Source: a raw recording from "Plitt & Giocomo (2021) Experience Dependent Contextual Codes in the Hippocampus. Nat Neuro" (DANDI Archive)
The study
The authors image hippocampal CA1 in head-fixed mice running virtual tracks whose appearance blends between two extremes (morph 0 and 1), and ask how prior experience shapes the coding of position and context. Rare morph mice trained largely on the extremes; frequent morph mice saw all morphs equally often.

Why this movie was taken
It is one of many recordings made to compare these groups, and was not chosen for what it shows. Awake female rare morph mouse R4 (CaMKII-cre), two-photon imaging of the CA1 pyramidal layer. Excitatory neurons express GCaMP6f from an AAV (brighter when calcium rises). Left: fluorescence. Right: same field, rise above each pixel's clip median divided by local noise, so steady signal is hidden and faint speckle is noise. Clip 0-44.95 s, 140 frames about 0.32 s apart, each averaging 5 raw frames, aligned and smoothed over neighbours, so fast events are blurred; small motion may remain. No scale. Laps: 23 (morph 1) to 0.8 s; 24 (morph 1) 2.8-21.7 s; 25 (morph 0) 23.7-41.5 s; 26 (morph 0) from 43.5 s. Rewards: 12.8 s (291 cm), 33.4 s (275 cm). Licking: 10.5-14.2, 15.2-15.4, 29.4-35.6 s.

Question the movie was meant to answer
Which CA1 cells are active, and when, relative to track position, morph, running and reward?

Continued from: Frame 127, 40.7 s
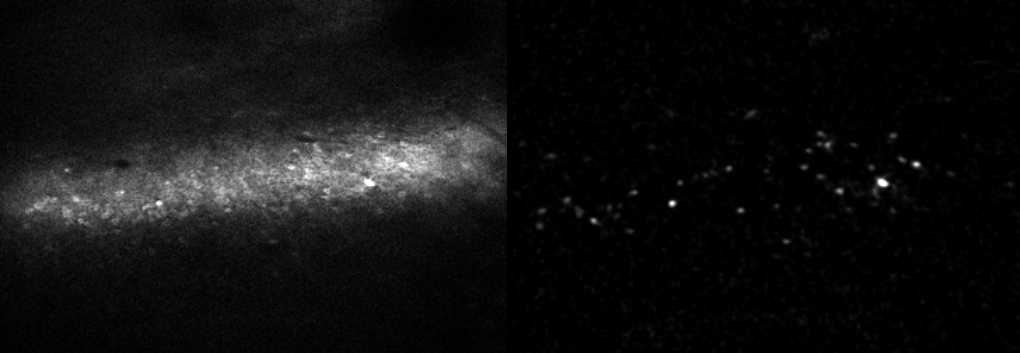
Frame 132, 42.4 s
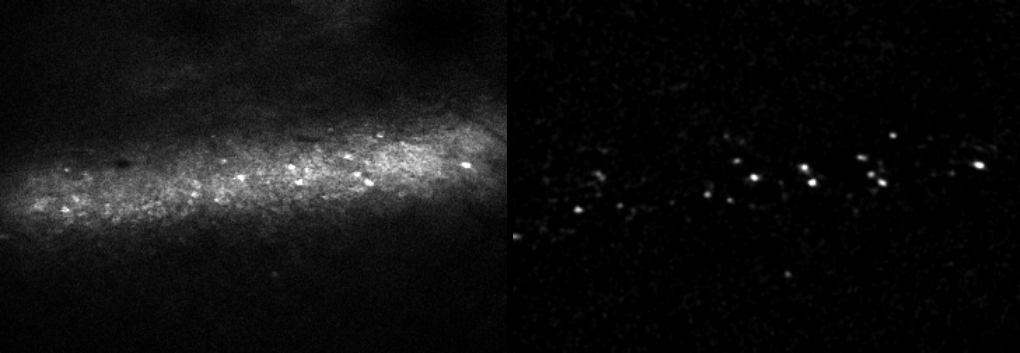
CA1 carries late-lap activity across the end of lap 25 (41.5 s) while a new group takes over in the gap. An upper-edge cell and a mid-layer cell start before the lap ends, faint at 40.7 s and strong by 41.4 s, so the transition cannot have triggered them. They hold to 41.7 s, then dim, the upper-edge cell faster. The former leader declines more slowly, and its diffuse surrounding signal has largely faded by 42.0 s, consistent with thin dendrites clearing calcium before the soma.

During the gap, a cell close to the mid-layer cell climbs past it by 42.4 s, another mid-layer cell strengthens, and a far-end cell, dim until 42.0 s, brightens sharply. The weak spot well outside the band also reappears at 42.0 s, in the same place as in both earlier gaps (2.6 and 23.0 s), and the mid-layer cell that fired beside it in those gaps is rising again, weakly. These two therefore respond around transitions after either morph. The displaced cell that fired after laps 23 and 24 (both morph 1) stays dark, so the rest of the gap group is not fixed. Neither licking nor reward occurs, and the mouse runs throughout; the changing scene could contribute.

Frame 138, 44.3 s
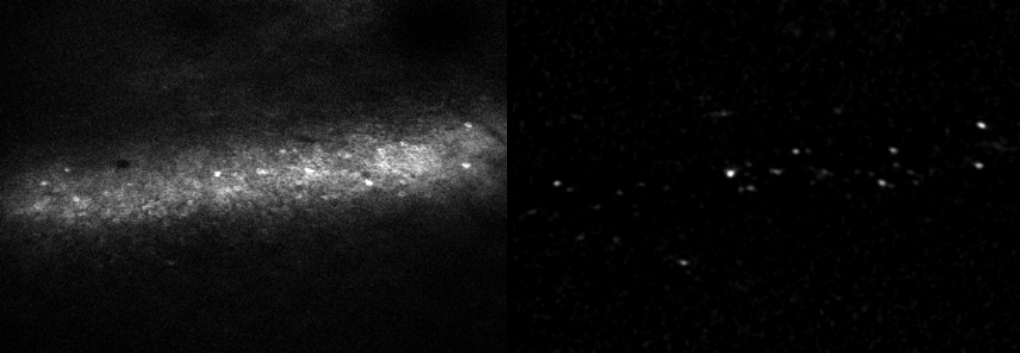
CA1 carries part of its gap activity into lap 26 (morph 0, from 43.5 s), then recruits cells that had also opened lap 25. The far-end cell stays strongest to 43.3 s and fades slowly, still visible at 44.3 s, so it probably fired repeatedly. A cell near the opposite end appears by 43.0 s and peaks around 43.3-43.7 s; it had fired at 22.6 s, in the gap before lap 25. Both rose before the lap began, so lap onset cannot have triggered them.

In the mid-layer, one cell dims as its close neighbour, first visible at 43.3 s, overtakes it by 43.7 s. Another nearby rises at 44.0 s and leads at 44.3 s. This leader is the cell that led at 24.6 s, at the same early-track stage of lap 25, and the whole active population at 44.3 s resembles that moment (correlation about 0.7) far more than the same stage of lap 24 (about 0.1). Repeating in the same morph but not the other is what context-dependent place fields predict. An upper-edge cell at the far end, also brightening now, is an exception: it had fired early in lap 24.

The weak spot outside the band has faded by 43.3 s; a different, elongated one, perhaps a dendrite, emerges by 44.0 s. Neither licking nor reward contributes.

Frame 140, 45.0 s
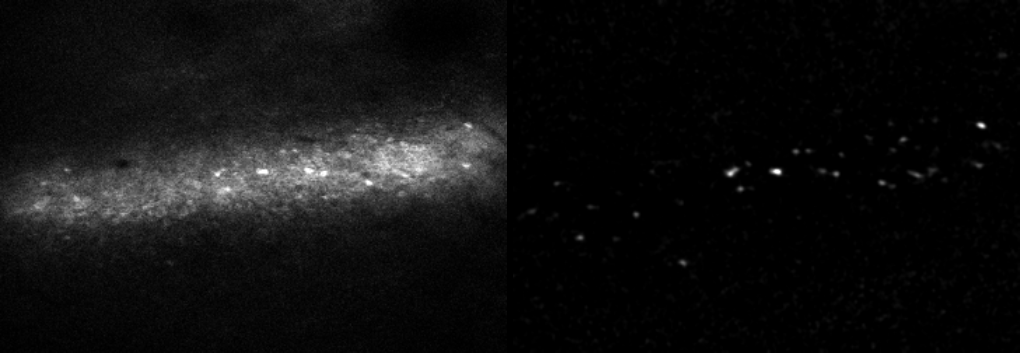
CA1 passes activity to a new mid-layer leader about a second into lap 26 (morph 0). The cell leading at 44.3 s dims, and its signal now extends to one side, perhaps because a touching neighbour has joined. Further along the layer, a cell that was faint at 44.3 s rises steeply by 44.6 s and leads at 45.0 s, as renewed burst firing would produce.

The far-end upper-edge cell stays bright, while the gap cell beside it and the near-end cell fade, probably clearing calcium. Near the far end, one cell weakens as its close neighbour slowly climbs. Such opposite changes again fit staggered early-track fields better than a uniform focus shift. The elongated site outside the band persists, so a brief noise fluctuation is unlikely.

The population still resembles the same stage of lap 25 (24.9 s; correlation above 0.5) and not that of lap 24 (near zero). Early-track activity thus repeats within morph 0 and changes between morphs, which ordinary lap-to-lap variability would not produce. Full laps of the same morph, with speed matched, would be needed to extend this to the rest of the track.

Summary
CA1 pyramidal cells fire in bursts that admit calcium, and GCaMP6f reports each burst as a brightening that outlasts the spikes. Throughout the movie a small, scattered minority of the layer was active, and its membership changed every second or so. Late-lap 23 cells faded as a gap cell peaked at 1.3-1.9 s. In lap 24 (morph 1), activity built in waves near 4.9 and 9.7 s, collapsed around reward (12.3-13.9 s), rebuilt from about 15.5 s and ran in staggered sequence to the lap's end. Lap 25 (morph 0) had a similar rhythm with largely different cells: early activity at 23.9-26.5 s, a build-up from 27.8 s to the movie's largest group at 31.4 s, thinning before reward at 33.4 s, and recovery from 35.9 s. Other cells fired across the gaps near 1-3, 22-24 and 42-44 s. Neighbours often changed in opposite directions, which fits overlapping place fields better than focus drift. Each lull came when the mouse slowed to 5-9 cm/s to drink, and each recovery as it ran on, so loss of running drive probably contributes. Speed alone does not set activity: it was thin at 51 cm/s (6-8 s) and greatest at about 16 cm/s (31.4 s).

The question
Largely. Cells are active in staggered groups along each lap (18.1-20.0 and 37.5-41.4 s), before licking and reward (9.7 and 27.8-29.1 s), sparsely after reward (13.9 and 34.6 s) and in the gaps (22.3 and 42.4 s). Licking did not silence the layer (10.5-12.3 and 29.4-31.4 s). For morph, matching sites by place in the field gives a clear answer. At equal track positions, the populations of lap 24 (morph 1) and lap 25 (morph 0) are uncorrelated on average (0.01). About 10 of roughly 75 active sites per lap fire in both, and only about two at the same position. By contrast, the first second and a half of lap 26 (morph 0) repeats that of lap 25 (0.56), with the same leading cell at 24.6 and 44.3 s. Similar contrasts appear elsewhere in this dataset: consecutive laps in one morph correlate at 0.31-0.44 in two other mice, while morphs 0 and 1 in another recording of this mouse give 0.02. This supports position coding that remaps between the extremes. Limits: only the start of the track is compared within a morph here, position is known every 2 s, and the last 0.8 s of lap 23 did not match late lap 24, although both are morph 1.

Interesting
1. Gap activity partly repeats. A mid-layer cell and a spot outside the band fire in all three gaps (near 2.6, 23.0 and 42.7 s). A displaced cell fires after the two morph 1 laps (1.3 and 22.3 s) but not after morph 0. A bridging cell fires before lap 25 and again from 40.1 s, before the end of that lap. They may code the track end, the transition or the coming start. Confidence in the repeats is high, in their meaning low. Test: many laps with varied gap length and morph order.

2. One lower-edge cell is active from 30.4 to 37.2 s, through reward, while others fade. It also flashed at 26.8 s, and was silent at lap 24's reward. A plain reward or drinking response is therefore unlikely; a field in this context, or one relative to reward, could explain it. Confidence in its persistence is high, in its meaning low. Test: move or omit reward in each morph and track licking and speed.

3. Close neighbours peak in turn (15.5-16.2, 30.4-31.4 and 43.3-43.7 s), and two distant cells that led together at 28.1-29.4 s do so again at 38.5 s, over a metre further on. Neighbours could be separately tuned or share local inhibition; work elsewhere finds no extra similarity among near neighbours (PMC12933062). The recurring pair could have two fields or follow a repeated scene feature. Confidence is moderate, since packed cells can blend their signals. Test: segment cells with neuropil correction, compare near and distant pairs over many laps, and shift landmarks.

